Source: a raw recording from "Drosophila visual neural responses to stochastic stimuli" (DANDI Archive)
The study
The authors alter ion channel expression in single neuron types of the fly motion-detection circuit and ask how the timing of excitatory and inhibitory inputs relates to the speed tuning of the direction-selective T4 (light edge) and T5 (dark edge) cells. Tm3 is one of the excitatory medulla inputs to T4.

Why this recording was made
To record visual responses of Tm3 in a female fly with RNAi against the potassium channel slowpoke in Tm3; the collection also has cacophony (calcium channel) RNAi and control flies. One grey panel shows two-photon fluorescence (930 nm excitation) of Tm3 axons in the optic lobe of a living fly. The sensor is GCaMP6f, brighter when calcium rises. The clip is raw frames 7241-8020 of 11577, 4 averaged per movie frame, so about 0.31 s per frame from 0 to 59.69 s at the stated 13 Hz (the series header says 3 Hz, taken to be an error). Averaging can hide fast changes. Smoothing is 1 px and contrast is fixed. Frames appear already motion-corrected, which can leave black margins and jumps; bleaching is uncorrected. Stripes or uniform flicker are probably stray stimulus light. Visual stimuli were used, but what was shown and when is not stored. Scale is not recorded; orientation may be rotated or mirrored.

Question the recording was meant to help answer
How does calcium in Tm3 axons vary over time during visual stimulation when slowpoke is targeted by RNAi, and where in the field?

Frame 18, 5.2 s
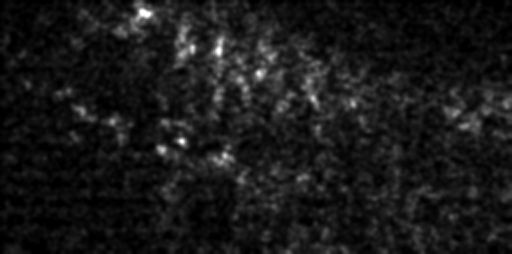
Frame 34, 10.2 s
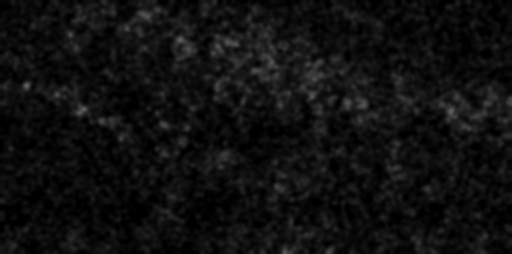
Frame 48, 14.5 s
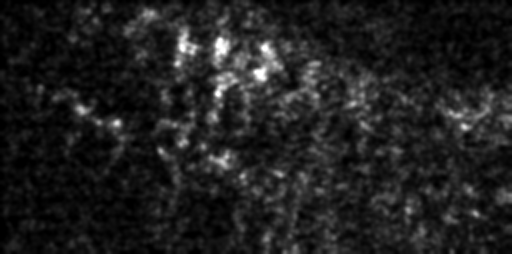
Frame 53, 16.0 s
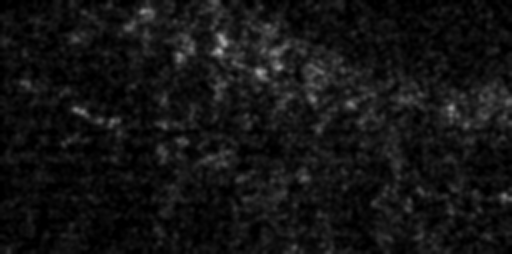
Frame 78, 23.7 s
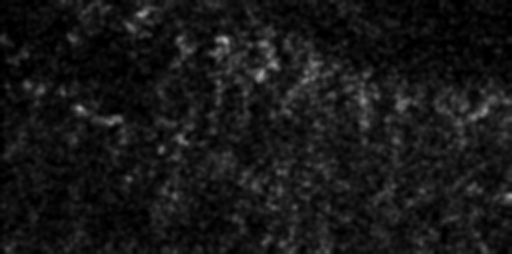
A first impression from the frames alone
Stray-light striping seems to return in the same part of each cycle and may be a hidden stimulus clock. By eye, horizontal stripes are clearest in frames soon after the late responses (5.2-8.3, 15.1-18.5, 25.5, 35.4-37.2, 45.8-47.7, 55.1-57.8 s) and weak or absent at 0-2.5, 10.2, 40.3, 49.2 and 59.7 s. The background attributes stripes to stray stimulus light. If so, a steady screen state may start close to the strong calcium rise and outlast it by seconds while Tm3 returns to rest. That would fit the transient response of Tm3 to maintained light in other work, and would give stimulus timing that the file does not store.

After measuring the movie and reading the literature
Stray screen light reveals when the stimulus changed
Faint stripes in these fly brain movies switch on and off every five seconds, most likely because leaked light from the visual display is being recorded, and they mark when the screen flickers weakly rather than the start of a steady light.

What could not be tested comes first. Raw frames, the stimulus file and the paper's Methods were unavailable, so the source of the stripes and the stimulus design are inferred. The evidence about what the screen showed during stripes rests mainly on one pair of flies.

Tm3 neurons carry brightness increments to the fly's motion-detecting T4 cells. The file stores no stimulus times, so stray light that recorded them would be useful. The stripes are real and act as a clock: 5 s on, 5 s off, in 6 of 6 movies, weakest in the dim control. At 13 frames per second they correspond to about 180 Hz, with a phase lag along each scan line, as expected for light that varies in time. Averaging four frames may weaken them but cannot gate them every 10 s.

The proposed biology fails. Mean background is lower, not higher, during stripes in 6 of 6 movies. Axon signal is higher without stripes in every cycle of three flies and weakly in the control; in main this holds once the onset transient is excluded, and one cacophony-RNAi fly shows no such pattern. Main peaks 0.6 s after stripe onset in 5 of 6 cycles, but on average in none of the five other movies. It is therefore not shown to be a slowpoke effect or a response to maintained light.

Background fluctuation in the striped half is 0.23-0.34 of that in the stripe-free half in 6 of 6. Two flies clipped from the same raw frame share the trace in 6 of 6 striped half-cycles (r 0.78-0.92) and 6 of 6 stripe-free ones (0.71-0.98). With axon signal regressed out, pooled r is 0.69 and 0.61. A simulated steady flickering light gave fluctuation only 0.01-0.05 of stripe amplitude, against 0.26 observed, though without the uneven mask. I therefore favour a weaker random stimulus during stripes (about 0.75) over blank grey (about 0.2).

Evidence from a third fly is mixed. Main matches the pair on 2 of 5 stripe-free segments. Its one candidate striped segment matches other5 (0.94, mismatched maximum 0.81) but not other2 (0.67, mismatched maximum 0.76). No single lag aligns main with any movie. Between the pair, row coherence in the striped half is at null for 3-9 cycles per frame, and stripe phase is itself partly shared, so a synchronised aliasing pattern is not fully excluded.

Stimulus bleed-through in fly two-photon imaging is known (PMC7515906). What is left is a practical case: in these six recordings the artefact supplies a stimulus clock that the archive does not.

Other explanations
1. Steady or blank grey screen during stripes (first reader's version of the screen): about 0.2. For: fluctuation 3-4 times lower in 6 of 6, axons quieter in most movies. Against: shared luminance in 6 of 6 striped half-cycles of one pair of flies, nearly white in time and not repeating between cycles. An aliasing pattern shared because both clips are synchronised is not fully excluded: stripe coefficients themselves correlate 0.44-0.70 between the flies.
2. A rise to maintained light at stripe onset with a transient Tm3 response: about 0.03. Against: mean dark level is LOWER in the striped half in 6 of 6 (main 9.70 v 10.47). Axon signal is higher without stripes in 6/6, 5/5, 5/5 cycles of other2, other3, other4, weakly in 5/5 of the control (1.09-1.67) and 5/5 of main (1.01-1.41) once the onset transient is excluded. Against this point: other5 shows no such pattern (2 of 6).
3. Mains or electronic noise (180 Hz is 3 x 60 Hz): about 0.02. Against: 10 s gating in 6 of 6.
4. Motion correction or display scaling: below 0.02; contrast is fixed and a phase lag runs along the line.
Main's peak at +0.6 s: an ON response to the last dark-to-mean step is possible. On one matched sequence other2 also rises (1.51, main 2.63), but on the other matched sequence neither rises much, and the relation to pre-onset level is weak (r = -0.57, n = 6). Not a shown slowpoke effect: absent in 2 of 2 other slowpoke flies.

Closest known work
PMC7515906 (opened at passages) is nearest: it says that stimulus light in the detection range of a two-photon microscope leaves an artefact in the image, in flies, and filters it out. Same: bleed-through. Left as new: the 5 s on/off stripe clock in these six recordings and part of a shared luminance sequence.
PMC13211874 (opened at passages): fly medulla imaging with white noise, grey-interleave baselines and a 100 Hz DLP synchronised with the microscope. Same kind of experiment; different neurons and design.
PMC8371135 (opened at passages): flash and contrast responses of T5 inputs; no stripe clock in the passages read.
From memory only, a lead: the same laboratory's contrast-adaptation paper; PMC7003801 could not be opened and a title search did not return it.

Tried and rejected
Rejected: constant or aperiodic stripes; broadband change (control-band AUC 0.48-0.64); stripe terms fully explaining the shared striped-half trace (0.84 falls to 0.81); noise repeating within a movie (epoch-pair maximum 0.58). One continuous lag aligns other2 with other5 (0.91) but not main with any movie (best 0.32-0.48), so main shares only part of the sequence. Raw row-profile correlation between the pair was -0.02 stripe-free and 0.22 striped; frequency-wise coherence replaced it and is above null only at some frequencies: in the striped half 1-2 and 10-18 cycles, not 3-9. The pre-onset luminance test is inconclusive. Averaging four frames and excerpting: these weaken fast flicker and stripes, and could alter the 0.23-0.34 ratio, but constant averaging cannot make a 10 s on/off cycle; motion correction could blur row timing.

